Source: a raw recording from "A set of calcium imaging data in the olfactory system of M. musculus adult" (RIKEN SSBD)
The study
In vivo two-photon GCaMP imaging of the adult mouse olfactory system, from sensory neurons to mitral/tufted cells, comparing activity during nasal airflow and during odors at several dilutions.

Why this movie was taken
It is one trial of a concentration series (amyl acetate and ethyl hexanoate at several dilutions, plus blanks) in a living, tracheotomized mouse. The label 'Aa100' is read as amyl acetate 1:100. GCaMP3 (brighter when calcium rises) reports mitral/tufted cells, inferred to be their dendrites in glomeruli. Both panels show the same 445 x 24 µm strip, 0.66 µm per pixel. Top: gray fluorescence, lightly smoothed. Bottom: dF/F against the mean of 48-53 s, 4 µm blur: black no change, red +30%, yellow +80%, white +150% or more, blue -25%, cyan -50%. There are 206 frames, 0.107 s apart, each the mean of 3 scans, covering 48.0-69.9 s of a 73 s recording. Artificial sniffing is inferred at one cycle per 0.6 s. Stimulus times were not recorded; odor onset near 55 s is only inferred from other sampled trials, and offset is unknown. There is no motion or bleaching correction, and detector offset is not subtracted.

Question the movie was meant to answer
Does fluorescence in this strip change during the trial, and if so where, when, in which direction, and with any relation to the sniff cycle?

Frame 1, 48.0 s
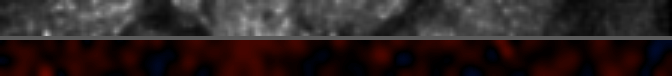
The strip most likely crosses several glomeruli of the olfactory bulb, where mitral and tufted cells spread their apical dendritic tufts. Patches of GCaMP3-bearing neuropil, tens of micrometres to about 100 µm wide, are separated by darker gaps. Those gaps probably hold periglomerular cell bodies, vessels or unlabelled tissue. From other work, each glomerulus collects axons from sensory neurons expressing one odorant receptor. Their glutamate depolarizes the tufts, calcium enters, and GCaMP3 brightens, while local interneurons limit or suppress the output. Some sensory neurons also respond to airflow itself, so sniffing can drive glomeruli without added odor.

Tracheotomy separates breathing from nasal airflow, so an artificial sniff can draw air through the nose at a set rhythm. This trial probably tests how amyl acetate, read as 1:100, adds to or reshapes any airflow-driven activity, and in which glomeruli.

For now the dendrites appear to be near rest. Their fluorescence lies close to the 48–53 s mean, with weak, patchy rises and a few small dips. A slightly broader rise covers one bright tuft region left of centre, which could be a sniff-phase calcium signal, slow drift or noise; a single frame cannot tell. Resting brightness reflects indicator amount as well as calcium, so brighter tufts are not necessarily more active.

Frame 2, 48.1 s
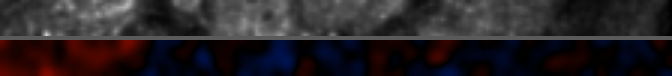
The mitral/tufted dendrites of the leftmost glomerulus probably take up a little calcium together: their GCaMP3 signal sits on average about 6% above the 48–53 s mean, and up to about 10% in places, across almost the whole imaged tuft, about 95 µm wide. The rise stops near the dark gap bordering that glomerulus, while neighbouring tufts sit at or slightly below the mean. A boundary-matched rise fits shared input from one receptor type better than random noise does. Because this precedes the inferred odor onset, airflow-driven sensory input in one sniff is a plausible cause, though spontaneous activity or a small tissue shift could also contribute. A return about 0.6 s later would support sniff locking.

The weak rise in the tuft left of centre, also about 6%, has already gone. At body temperature GCaMP3 releases calcium with a half-time of about 0.13 s [PMC4630588], so the tail of a small calcium transient could fade this quickly; noise is not excluded. The faint dips elsewhere are too small to call inhibition.

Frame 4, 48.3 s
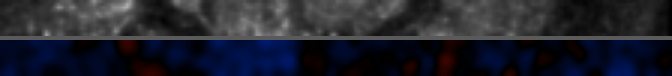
The dendritic tufts of the leftmost glomerulus lose their signal in about 0.2 s. GCaMP3 fluorescence first fades unevenly, lasting longest beside the bordering gap, then falls to about 3% below the 48–53 s mean across most of the tuft. If this is calcium, sensory drive was probably brief, and pumps and exchangers then cleared calcium from the dendrites. A fall this small and quick is within reach of GCaMP3, whose calcium unbinds with a half-time of about 0.13 s at body temperature [PMC4630588]. Axial tissue movement remains possible, although bright landmarks hold their place.

The tuft left of centre drops about 7% below the mean and stays there for two frames, fairly evenly out to its edges. That coherence makes pure noise unlikely and suggests its 48.0 s rise was the end of a sniff-phase signal. Because the reference mean would include any sniff peaks, this dip could simply be a trough between them; it does not establish inhibition. The remaining tufts show only scattered flicker.

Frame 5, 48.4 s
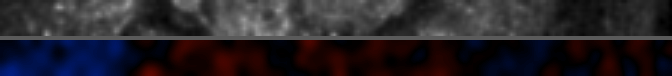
The two glomeruli on the left now move in opposite directions, which suggests their mitral/tufted dendrites follow different timing rather than one shared signal. In the leftmost tuft, GCaMP3 falls further below the 48–53 s mean, almost uniformly up to its bordering gap. The tuft left of centre recovers from its dip to about the mean or slightly above, as does part of the central tuft.

If airflow drives both, their sensory input probably peaks at different sniff phases. In other work, glomeruli do differ in sniff latency, through receptor sensitivity and local inhibition. The recovery comes about 0.4 s after the earlier weak rise, so it could be the start of the next 0.6 s cycle, but less than one full cycle has been seen.

The leftmost decline fits calcium clearance after a brief input, without requiring active inhibition. Opposite signs argue against a field-wide brightness change, but not against tilt or axial movement of the tissue.

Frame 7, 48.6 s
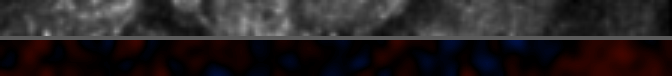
The leftmost glomerulus has come out of its trough. Its mitral/tufted dendrites still sit about 4% below the 48–53 s mean at 48.5 s, then return to about the mean within one frame, leaving only patchy flicker. A second rise is due near 48.7 s if the tuft follows the 0.6 s sniff, so this could be calcium starting to re-enter the dendrites on renewed airflow input, but no new peak is visible yet.

The tuft left of centre and the central tuft do the reverse: their weak GCaMP3 rise strengthens to about 7% and 4% at 48.5 s, then is mostly gone by 48.6 s. That peak comes about 0.5 s after the rise at 48.0 s, roughly one sniff, and about 0.4 s after the leftmost tuft's peak. The glomeruli are therefore probably out of step rather than exactly opposed, as expected if receptor latency sets when airflow drives each one. The dim tissue at the far right also rises weakly over these two frames, but low photon counts make it less reliable there. Less than two cycles have passed, so cyclic tissue movement cannot yet be excluded.

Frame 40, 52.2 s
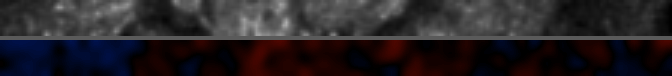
The olfactory bulb keeps a regular weak rhythm before the inferred odor onset, with no sustained change in resting calcium signal. Several glomeruli swing once per 0.6 s cycle: the leftmost tuft by about 6% either side of its mean, the left-of-centre tuft by about 8%, the central tuft by about 4%. The right-of-centre glomerulus barely takes part, at about 1%. The leftmost tuft peaks about 0.2 s after the left-of-centre tuft, while the central tuft peaks nearly with it, so the tufts are out of step by about a third of a cycle rather than opposed. The leftmost rises at 49.9 and 50.5 s are somewhat larger, about 10%.

Repeating airflow-driven input, arriving at a different sniff phase in each glomerulus, is the likeliest cause. Other work finds sniff-locked activity without odor in both sensory axons and mitral/tufted cells, at differing phases [PMC7378796]. Here the swing fills each tuft fairly evenly and is much weaker in the gap bordering the leftmost tuft, while landmarks move sideways by less than 0.1 µm with the sniff. Tissue movement is therefore a poor main explanation, although small axial movement is not excluded. A spot in the gap brightens for a single frame at 51.5 s while everything around it holds its place; one frame cannot identify its cause.

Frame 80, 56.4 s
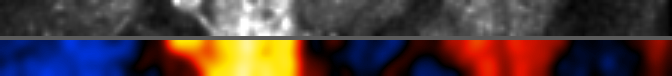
The olfactory bulb switches from weak rhythmic activity to a strong, glomerulus-specific response at about 55.0 s, probably to amyl acetate. In the tuft left of centre, mitral/tufted dendrites jump to 25% above baseline at 54.9 s, reach about 95% by 55.5 s and peak near 105% at 56.0 s, with sharp borders and landmarks in place. Tissue movement cannot explain that; strong receptor input can. A soma-like body in the adjoining gap brightens with the tuft, along with its process into it, so it is probably an external tufted cell. A no-odor trial of the same strip shows no such rise in either responder.

The glomerulus right of centre joins at 55.0–55.1 s and follows each sniff: it peaks near 20%, then 43% at 55.6 s and 46% at 56.2 s, falling to 10–20% between. The stronger tuft barely fluctuates. Strong, continuous receptor drive or calcium outlasting each sniff could hide the cycle. Simple indicator saturation is unlikely, because the same tuft exceeds 140% in a 1:2700 trial.

The leftmost glomerulus falls within half a second to about 15% below baseline, and its sniff swing shrinks from about 5% to 1–2%. The central tuft's swing shrinks too, without a lasting drop in mean. The odor therefore seems to cancel airflow-driven activity there, through less sensory glutamate or through bulbar inhibition. The same suppression would be hard to produce by movement, since the sniff continues in the right-of-centre glomerulus.

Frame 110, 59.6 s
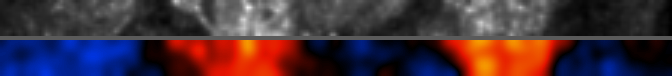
The odor response shifts in balance between two glomeruli. In the tuft left of centre, mitral/tufted dendrites decline steadily from about 90% above baseline to about 30–45%, and the adjoining soma-like body fades with them. The glomerulus right of centre strengthens over its first few sniffs, from a 46% peak at 56.2 s to 62% by 57.4 s, then holds a plateau: its peaks stay at 62–64% and its troughs near 36–41% to 59.2 s. Because one grows while the other wanes, odor offset, bleaching or a field-wide brightness change cannot easily explain both. In the first glomerulus, sensory neurons are probably adapting; glomerular glutamate imaging shows that adapting and slowly building inputs can coexist, with calcium in mitral/tufted cells following them [PMC8059884]. The second may receive slowly building receptor drive or be released from inhibition.

The right-of-centre glomerulus follows every sniff, peaking at 59.2 s about 3.0 s (five sniffs) after 56.2 s. The weakening tuft regains a swing of about 6–7% from 57.4 s, as its continuous drive subsides.

The leftmost glomerulus remains about 15% below baseline with almost no sniff swing, so the suppression is sustained. A no-odor trial also shows a slower sag of about 10% here, but with its swing largely kept, so part of the lowered mean may come from the delivery itself rather than the odor.

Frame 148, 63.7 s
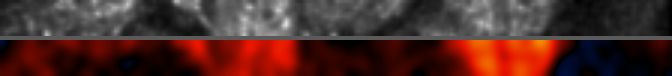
The olfactory bulb leaves its odor state abruptly at about 61 s. The leftmost glomerulus jumps from 18% below baseline at 61.0 s to 4% below at 61.4 s and reaches the mean by 61.8 s, and its sniff swing returns to about 6–7%. The central tuft and far-right tissue regain their swings within about the same second. A return this fast, with the rhythm restored, makes slow drift or bleaching a poor explanation for the earlier drop and fits released inhibition or recovered sensory drive. The stimulus probably ended here: in a no-odor trial of the same strip a weak response at the far right also ends near 61 s, although offset was not recorded.

The glomerulus right of centre does not switch off. Its sniff-paced peaks of about 55% stop at about 61 s, and its dendrites then rise to a broader maximum of about 73% at 61.6 and 62.3 s, before falling to about 37% by 63.7 s. An odor-off response, release from inhibition or lingering tonic input could do this; slow calcium clearance alone cannot produce a new rise.

The tuft left of centre keeps an elevated mean of about 30%, but its sniff swing grows from about 8% to 14%, reaching 45% at 63.5 s from 14% at 63.2 s. Airflow now probably drives these dendrites harder than before the odor, through residual odorant or raised sensitivity. The leftmost tuft still peaks about 0.2 s later in each cycle.

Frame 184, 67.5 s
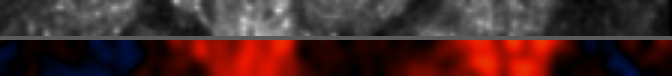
The two odor-responsive glomeruli now differ: one answers every sniff, while the other slowly relaxes with only occasional sniff-paced rises. In the tuft left of centre, mitral/tufted dendrites swing in every cycle between about 12–20% and 40–45% above baseline; one cycle runs from 20% at 66.9 s to 43% at 67.1 s and down to 12% by 67.4 s. That peak follows the 63.5 s one by about 3.6 s, or six sniffs, with similar size. The fast rise and slower fall suit a calcium transient. The swing, about 13%, is nearly twice that before odor, so lingering odorant or heightened sensitivity probably still boosts airflow input.

The glomerulus right of centre slips from about 37% to 23–28%. Two rises of about 10%, peaking near 66.2 and 66.9 s, suggest sniff-paced input returning briefly, about 0.4 s after the neighbour's peaks. A decline over seconds is too slow for calcium clearance alone; persistent depolarization or lingering, adapting receptor drive fits better.

The leftmost glomerulus has its rhythm back, and from 65.5 s its peaks reach 12–13% above baseline, slightly higher than before odor. It keeps peaking about 0.2 s after the left-of-centre tuft, and the central tuft and far-right tissue rise nearly with that tuft. These phases match the pre-odor ones, which fits airflow-driven input at fixed latencies.

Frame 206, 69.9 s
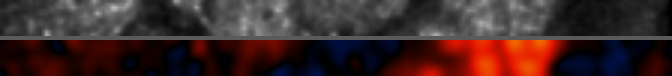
The tuft left of centre still answers every sniff, while the glomerulus right of centre does so only now and then. In the tuft left of centre, mitral/tufted dendrites rise from about 13% above baseline at 69.3 s to 44% at 69.5 s, then drop to about 5% by 69.9 s. That peak comes 2.4 s, or four sniffs, after the one at 67.1 s. The putative external tufted cell body in the gap brightens and fades with this tuft, from 8% to 35% and back to 3%, supporting their link.

The glomerulus right of centre rests near 20% for most cycles, with a small rise near 68.1 s and then a clearer climb from 18% at 69.6 s to 33% at 69.9 s, while its neighbour falls. Its slow relaxation has thus nearly levelled off and sniff-paced input occasionally shows through. In that last sniff the two glomeruli alternate, perhaps because receptor latency or local inhibition sets a later phase, but the cycles in between are too weak to show a regular alternation.

Odor-related input or lasting sensitization probably persists in both. The leftmost glomerulus peaks at about 13% at 69.8 s, again 0.2–0.3 s after its neighbour, as throughout its rhythmic periods.

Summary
Mitral and tufted cells receive sensory-neuron input in glomeruli, and GCaMP3 reports the calcium that follows in their dendritic tufts. From 48 to about 55 s, weak swings of 4–8% follow a 0.60 s cycle in the leftmost, left-of-centre and central tufts, with the leftmost peaking about 0.2 s after its neighbour; airflow-driven input is the likeliest cause. Probable amyl acetate arrives at about 55.0 s. The left-of-centre tuft starts first, at 54.9 s, peaks near 105% at 56.0 s and falls to 30–45% by 59.6 s. The right-of-centre glomerulus starts about one frame later, builds over its first sniffs to peaks of 62–64%, and dips to about 40% between them. The leftmost glomerulus drops about 15% below baseline and nearly loses its rhythm; the central tuft and far-right tissue lose most of theirs too. At about 61 s these rhythms return within a second, while the right-of-centre glomerulus loses its sniff-paced peaks, rises to about 73% at 61.6–62.3 s, and declines to about 20%. The left-of-centre tuft then swings with each sniff between about 12–20% and 40–45% to the end.

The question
Yes: fluorescence changes strongly, and the movie shows where, when and in which direction. Two glomeruli rise at 54.9–55.1 s; the leftmost falls at the same time, stays low until 61.0 s and is back at baseline by 61.8 s. The relation to the sniff is clear in period and partly in cause. A 0.60 s component explains 86–92% of the pre-odor fluctuation in the leftmost, left-of-centre and central tufts, and a similar period paces the right-of-centre response from 55 to 61 s. Landmarks move sideways by less than 0.1 µm with the sniff, and the swings vanish in some tufts while others follow it, so movement is a poor main explanation, though axial movement was not measured. A blank trial keeps the weak rhythm but shows no rise in the two responders; it does show a slower sag of about 10% in the leftmost glomerulus. Airflow and valve times were not recorded; the shared change near 61 s suggests offset, and one trial cannot establish dose dependence.

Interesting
1. Odor seems to switch off airflow-driven activity in non-responding glomeruli: the leftmost tuft loses both mean signal and most of its rhythm for 6 s, then regains both. The blank reproduces part of the sag but largely keeps the rhythm. Lateral inhibition is possible, but in other work suppressed mitral/tufted calcium nearly always came with reduced glutamate input [PMC8059884]. Confidence is high for the event, low for cause. Image glutamate and sensory terminals, and block local GABA receptors.

2. The right-of-centre glomerulus follows each sniff during odor, then gives a larger, tonic signal just after the probable offset. Release from inhibition, an odor-off response or lingering odorant could explain it. In a 1:2700 trial it instead declines after about 61 s, and both responders peak higher (about 140% and 135%) than here, so the strongest odor is not giving the strongest response. Adaptation, inhibition or trial order could explain that. Record odor concentration, randomize dilutions and vary pulse length.

3. After the probable offset the left-of-centre tuft swings nearly twice as much as before odor, and its putative external tufted cell follows. Lingering odorant or lasting sensitization could explain it; confidence is high for the swing, low for mechanism. Record airflow, pause sniffing after odor and purge the nose with clean air.

